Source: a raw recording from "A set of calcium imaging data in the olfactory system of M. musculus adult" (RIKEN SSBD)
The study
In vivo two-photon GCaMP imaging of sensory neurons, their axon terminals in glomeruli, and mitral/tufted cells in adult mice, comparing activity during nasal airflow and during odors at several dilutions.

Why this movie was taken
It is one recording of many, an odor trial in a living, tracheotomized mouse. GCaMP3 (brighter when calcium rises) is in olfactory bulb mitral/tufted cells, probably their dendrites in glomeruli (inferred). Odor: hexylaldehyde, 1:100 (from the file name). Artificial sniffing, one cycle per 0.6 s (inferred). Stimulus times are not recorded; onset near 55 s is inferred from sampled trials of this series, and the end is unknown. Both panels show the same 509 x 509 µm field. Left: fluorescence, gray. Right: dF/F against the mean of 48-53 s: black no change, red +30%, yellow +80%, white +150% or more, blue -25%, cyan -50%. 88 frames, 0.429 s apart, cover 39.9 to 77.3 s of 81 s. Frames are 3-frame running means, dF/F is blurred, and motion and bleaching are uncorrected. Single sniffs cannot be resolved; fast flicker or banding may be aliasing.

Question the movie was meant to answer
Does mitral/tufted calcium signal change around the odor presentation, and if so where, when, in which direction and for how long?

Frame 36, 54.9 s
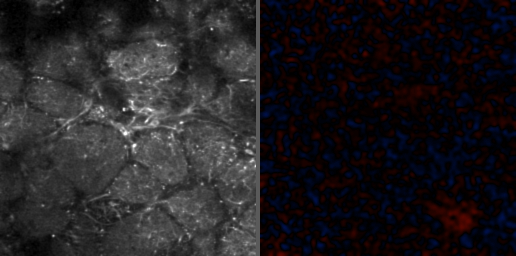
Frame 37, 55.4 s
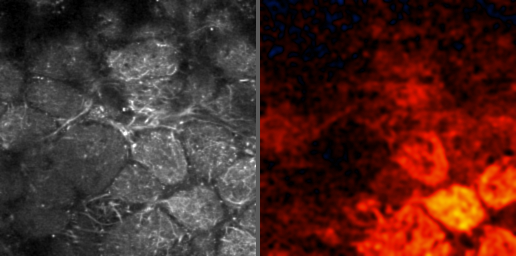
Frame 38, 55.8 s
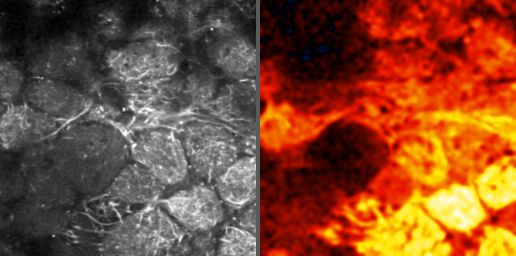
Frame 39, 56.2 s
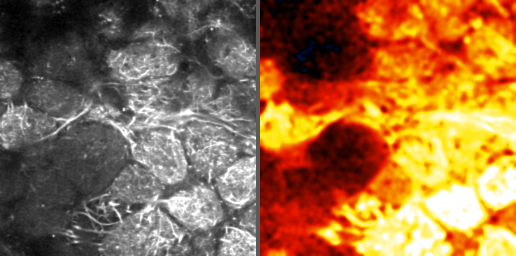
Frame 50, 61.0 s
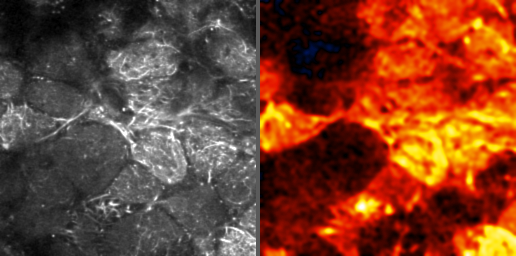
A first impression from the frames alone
The earliest, strongest output-cell responses end first, well before the shared fall. Seen: the leading glomerulus and its edge neighbour exceed +150% by 56.2 s, drop to about +40% by 58.0 s and are near baseline by 61.0 s. The large glomerulus below collapses about a second later. The wedge and corner glomerulus stay at +60-100% until about 67-68 s. My notes record the same order in two repeat trials. Established: receptor-neuron adaptation, spike block at high concentration and presynaptic GABA feedback can all shorten strong drive. Inference: at 1:100 the best-tuned channels may signal onset while less well-tuned ones signal odor presence, so the late map would misrank odor affinity.

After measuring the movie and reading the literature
Three strongest odor responses collapse within seconds
During a strong odor lasting roughly 12 seconds, the three most strongly activated of ten measured units in one mouse's smell centre fell nearly silent within about five seconds while the other seven stayed active for longer, the same way in all three trials.

The tests that would settle the cause could not be run: there is no dilution series, no sensory-axon or glutamate recording, no receptor block and no odor timing in the three movies offered.

What is seen is a sharp split. Of ten hand-drawn responding glomeruli, the three with the largest peaks are the three that end early, in three of three trials. In the main movie they reach +213, +195 and +173%, and are down to +13-20% by 61.0 s, with widths at half-peak of 1.7-2.2 s. A central glomerulus and the corner one peak at +146 and +155% and still show +64 and +77% at 67.4 s. The collapse fills whole glomeruli: 94-97% of their pixels fall below a fifth of the peak, against none in the two sustained ones. Clipping, drift and the 3-frame averaging cannot explain a 10 s difference between neighbours.

What is not seen is a rule. Across ten glomeruli the rank correlation between peak and persistence is -0.42 to -0.55 (p 0.10-0.23), and without the three it reverses; tiles outside that corner of the field show almost none. The field-wide correlation I first relied on comes from the three adjacent glomeruli. Onset does not predict duration either: the leading glomerulus is first, but the sustained corner starts as early as the other two. So 'the earliest and strongest end first' should read 'the three strongest of ten, including the earliest, end first', in one field of one animal.

After the shared fall near 67-68 s, the large glomerulus returns in three trials and the edge neighbour clearly in two; the leader does not by 77.3 s. Two regions that had not fully collapsed also rise, one of them first. I therefore withdraw the mirror-order reading.

The best explanation (inferred, about 55%) is adaptation or spike block in overdriven receptor neurons. It matches PMC8059884, the nearest paper opened, where higher concentration makes glutamate input adapt most in the most sensitive glomerulus, and by title Lecoq et al. 2009, which could not be opened. Bulb inhibition, terminal depression and receptor-specific kinetics remain open; PMC11908152 and PMC8474650 favor the bulb. That late maps misrank affinity was not tested, since affinity was not measured.

The source paper was not readable. This is a clean, repeatable new case of a published kind of event. Near-complete loss of output-cell calcium and its late return in two of three glomeruli are the parts I did not find in print.

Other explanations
1. Bulb inhibition (intra- or interglomerular, including GABA), about 20%. For: PMC11908152 finds more sensitive M/T glomeruli more non-monotonic and models this with inhibition; the three form one contiguous lower-right group, which a local circuit effect could produce. Against: that paper calls its drop 'not a rapid adaptation'. Not testable here.
2. Depression of sensory-terminal release, or M/T depolarization block, about 15%. For: would select strong drive. Against M/T block: calcium might be expected to stay raised, but it falls close to baseline (inference).
3. Receptor-specific kinetics unrelated to drive, about 8%. For: no graded relation outside the three; E is strong and sustained. Against: the three are still the strongest in 3 of 3 trials.
4. Imaging or processing artefact, about 2%. Clipping avoided; shift at most 0.3 px; no repeated frames (main movie); neighbours behave differently; repeats in 3 trials.
5. Early end of the odor, under 2%: D, E and G hold until a shared fall near 67-68 s in all three trials.
Late return of B and C: recovery from overload, rebound, or delayed network activity that also reaches non-collapsed I and P; these cannot be separated.

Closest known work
Nearest opened: PMC8059884 (Moran et al. 2021; passages read). Same: higher concentration makes glomerular responses adapt during the odor, most in strongly responsive glomeruli, while weaker ones facilitate. Differs: glutamate sensor, 2-8 s odor, other odorants. Left as new: near-complete loss of M/T dendritic calcium in three glomeruli with hexylaldehyde over about 12 s, and a late return in two of them.
Not openable: Lecoq, Tiret and Charpak 2009 (PMC6666444), 'Peripheral adaptation codes for high odor concentration in glomeruli'; by title the same phenomenon, details unchecked.
PMC11908152 (passages read): sensitive M/T glomeruli respond less at high concentration; amplitude effect, not rapid adaptation.
PMC8474650 (passages read): M/T adaptation to repeated pulses differs between glomeruli while input stays fairly stable.
PMC6045664 (passages read): discusses depolarization block in receptor neurons; mechanism lead only.
PMC4585128 (passages read; abstract): habituation after 30 s odor attributed to reduced peripheral input.

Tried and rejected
- Graded 'stronger means shorter' rule: not supported once A-C are removed.
- 'Earlier means shorter' rule: not supported beyond the leading glomerulus.
- Mirror-order collapse and return: not supported (A and B tie; C is stronger than B but falls later; I and P also rise).
- Color-scale clipping: avoided with the grey panel; result stable for gamma exponents 1.0-1.5 in the main movie.
- Drift or repeated frames: shift at most 0.3 px; no identical consecutive frames in main. A check crashed on the second movie; pixel fractions and timings for all three were rerun in a check, but the gamma and repeated-frame checks in the third movie were not.
- Averaging: a 3-frame running mean blurs onsets and falls by about one frame (0.43 s) and cannot create a difference of about 10 s between neighbouring glomeruli; it does make the sub-0.2 s latency ranks unreliable. The excerpt stops at 77.3 s and cuts off the late return.

